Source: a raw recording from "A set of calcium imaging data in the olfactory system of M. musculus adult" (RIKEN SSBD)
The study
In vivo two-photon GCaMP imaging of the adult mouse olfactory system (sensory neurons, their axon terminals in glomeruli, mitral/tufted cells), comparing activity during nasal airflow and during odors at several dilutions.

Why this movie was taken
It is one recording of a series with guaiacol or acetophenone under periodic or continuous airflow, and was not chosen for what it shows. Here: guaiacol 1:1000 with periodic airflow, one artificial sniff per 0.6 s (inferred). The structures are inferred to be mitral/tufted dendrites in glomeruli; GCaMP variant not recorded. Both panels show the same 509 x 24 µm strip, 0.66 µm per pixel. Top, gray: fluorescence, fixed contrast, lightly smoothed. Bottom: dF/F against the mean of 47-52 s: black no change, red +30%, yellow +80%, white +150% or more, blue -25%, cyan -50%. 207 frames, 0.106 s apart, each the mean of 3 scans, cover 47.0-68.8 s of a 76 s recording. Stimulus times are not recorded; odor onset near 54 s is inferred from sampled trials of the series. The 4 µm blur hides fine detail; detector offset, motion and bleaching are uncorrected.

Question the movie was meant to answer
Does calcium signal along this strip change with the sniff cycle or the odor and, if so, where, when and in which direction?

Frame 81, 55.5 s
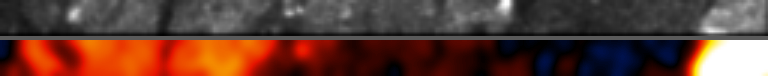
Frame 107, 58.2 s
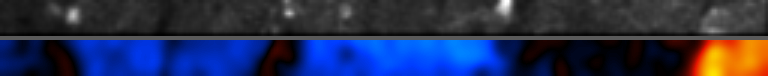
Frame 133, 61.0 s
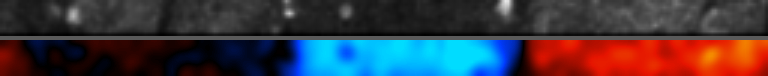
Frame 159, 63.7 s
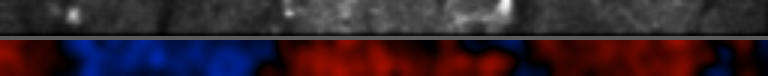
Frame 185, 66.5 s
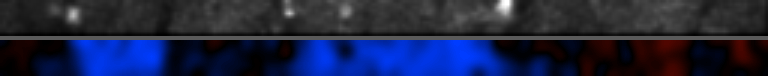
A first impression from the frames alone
Central tufts skip a sniff as odor drive ends, then recover over about 1.5 s. Seen: the center follows airflow through most of the odor (peak near +37% at 60.1 s). It then misses the next sniff, sinks to about -47%, makes one weak rise and peaks again near +14% at 62.0 s. The smaller domain and the neighbor still answer the missed sniff, so airflow arrived. The earlier notes report the same event in a second guaiacol trial. Silence at odor end, rather than during odor, in a glomerulus whose airflow response was barely changed by the odor is unexpected. Inference: post-odor inhibition, a depolarized state that collapses, or briefly depressed sensory input.

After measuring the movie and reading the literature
Smell-driven glomerulus misses the next clean-air sniff
In both of two trials, one smell-relay cluster in the mouse brain that a smell had been driving gave no response to the first sniff after the smell-driven sniffs stopped, about 40% of its usual response to the second and over 90% to the third, while clusters on either side answered the missed sniff.

No flow trace, blank valve trial or sensory-terminal recording exists here, so cause and mechanism are untested. One test went against a wider rule: of eight domain-trials strongly driven by odor in the matching continuous-air movie, only four skip the first post-odor sniff. Odor drive alone does not produce the event.

What is seen is narrower and firm. Dendrites in one central domain, probably one glomerulus, respond to every artificial sniff, even of clean air. Its rise per sniff is 89±6% before guaiacol and 96±5% during it; the next sniffs give 0, 34, 85 and 87%. The second guaiacol/periodic trial gives -6, 39, 84 and 80%: 2 of 2 trials. The left and right domains answer the missed sniff at 68-80% of their pre-odor size. A complete loss of airflow is therefore unlikely, but a modest dip is possible.

Processing is unlikely to have made it. Averaging three scans gives 0.106 s per frame against a 0.6 s sniff, and no pre-odor or odor sniff rises less than 76%. All thirds of the domain go dark together, landmarks are stable, and display gamma cannot remove a single beat. The excerpt covers the whole event. The choice of 47-52 s as baseline sets the percentages but not the missing rise. The fall has the 0.22 s time constant seen at odor end in continuous air, so it may be indicator decay after one missing input.

The reader asked why a glomerulus barely changed by odor should fall silent when odor ends. In 2 of 2 continuous-air guaiacol trials the same domain is flat before odor and then pulses above 300%. It is odor-driven, and its odor-plus-air response happens to match its former air response. Small phase shifts, below one frame, agree. The missed beat is the eleventh after ten odor-locked cycles.

Against a simple adaptation account, the strongly driven right-edge glomerulus does not skip relative to its own baseline, and the left domain does not skip but stays near half size while the center fully recovers. The right-edge glomerulus's very large second response suggests odor may linger. In acetophenone every domain fails at the first sniff, so that trial cannot serve as support.

I favour post-odor suppression of this glomerulus's airflow response, about 75% likely, by sensory adaptation, bulbar inhibition or both. The nearest paper opened, PMC13066794, reports inverted mitral/tufted activity after odor; what is left as new is the sniff-by-sniff omission of an airflow response in one glomerulus. The likely source, Iwata and colleagues 2017, could not be read and may plot it.

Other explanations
(a) Flow or valve dip at odor end: against it, in 2 of 2 guaiacol trials the left and right domains answer the missed sniff at 68-80% of their pre-odor rise, no smaller than most of their next sniffs. For it, those answers are below full size, all five domains fail together in acetophenone, and there is no flow trace. A modest dip that this glomerulus amplifies is not excluded. About 12%.
(b) Sensory-neuron adaptation: for it, the seconds-long undershoot in continuous air, and a fall no faster than indicator decay. Against it as sole cause, the strongly driven right-edge glomerulus does not skip relative to its own baseline (70%, 150%), and the left domain shows the opposite course: no skip, but about half size at 65-67.5 s, when the center is at 109-110%. Different receptors could adapt differently. About 40% as main cause.
(c) Bulbar inhibition or intrinsic after-suppression: for it, short duration, glomerulus-specific form and quick return. The right-edge glomerulus also has an off-phase rebound at 61.2-61.3 s in continuous guaiacol, which lingering odor could also give. Output-cell calcium cannot locate it. About 35-40%, overlapping with (b).
(d) Residual odor acting on the receptor: the right-edge glomerulus gives 372-497% of its baseline rise at the second post-odor sniff, so lingering odor is possible and the eleventh sniff may not be clean. Guaiacol excites this center, so simple antagonism is unlikely. About 8%.
(e) Motion, focus or bleaching: below 1%.
(f) The neighbours' answer is release from inhibition and not airflow: in continuous air the post-odor bump is 3-5% on the right (clean-baseline 95th percentile 23-25%) and 6-13% on the left (11%), so no such release on the right and at most a small one on the left. About 3%.

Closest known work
PMC13066794 (passages opened): nearest. Two-photon imaging of mitral/tufted glomerular dendrites in awake mice, 5 s odors. Odor-off activity is anticorrelated with odor-on activity and lasts for seconds; adaptation and inhibition are discussed. Same: suppression after odor in odor-driven glomeruli. Left as new: the sniff-by-sniff form against artificial airflow, a full omission then about 40% then over 90%, in one glomerulus, 2 of 2 trials.
PMC8059884 (passages opened): glutamate and calcium on mitral/tufted dendrites with artificial inhalation; suppression in the output cells is nearly always matched by reduced input. It treats during-odor dynamics; no airflow response after odor in what I read.
PMC4585128 (passages opened): habituation from reduced peripheral input after 30 s odor, recovering over minutes; much slower, and tested with odor.
PMC6397952 (passages opened): mitral/tufted cells report concentration decrements from sniff to sniff; not total omission of an airflow response.
PMC12506969 (passages opened): airflow sensing in the bulb; background and summary of Iwata 2017.
PMC13116878 and PMC7378796, passages opened: airflow or respiration drive of receptor neurons; no post-odor skip in what I read.
PMC7335155 (passages opened): odor antagonism in receptor neurons.
PMC5719977 (passages opened): history dependence on odor backgrounds; nothing on offset found.
PMC6596515 and PMC4299258: not in the open collection.

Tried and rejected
"The skip goes with odor drive": my earlier claim, withdrawn; 4 of 8 driven domain-trials skip. "The right-edge glomerulus also nearly misses the sniff" in guaiacol: withdrawn; it gives 70% and 150% of its own pre-odor rise. Acetophenone as an exchange test: withdrawn as evidence, since all five domains fail together there. Flow dip tested through simultaneous neighbours: not supported in guaiacol, not excluded. Motion, focus, saturation and frozen frames: not the cause. A faster-than-decay active fall: not found. The reader's premise that the center's airflow response persists unchanged during odor: rejected as an inference, because odor alone drives this center strongly without sniff pulses. Absolute fluorescence between movies: dropped, since display scaling may differ.

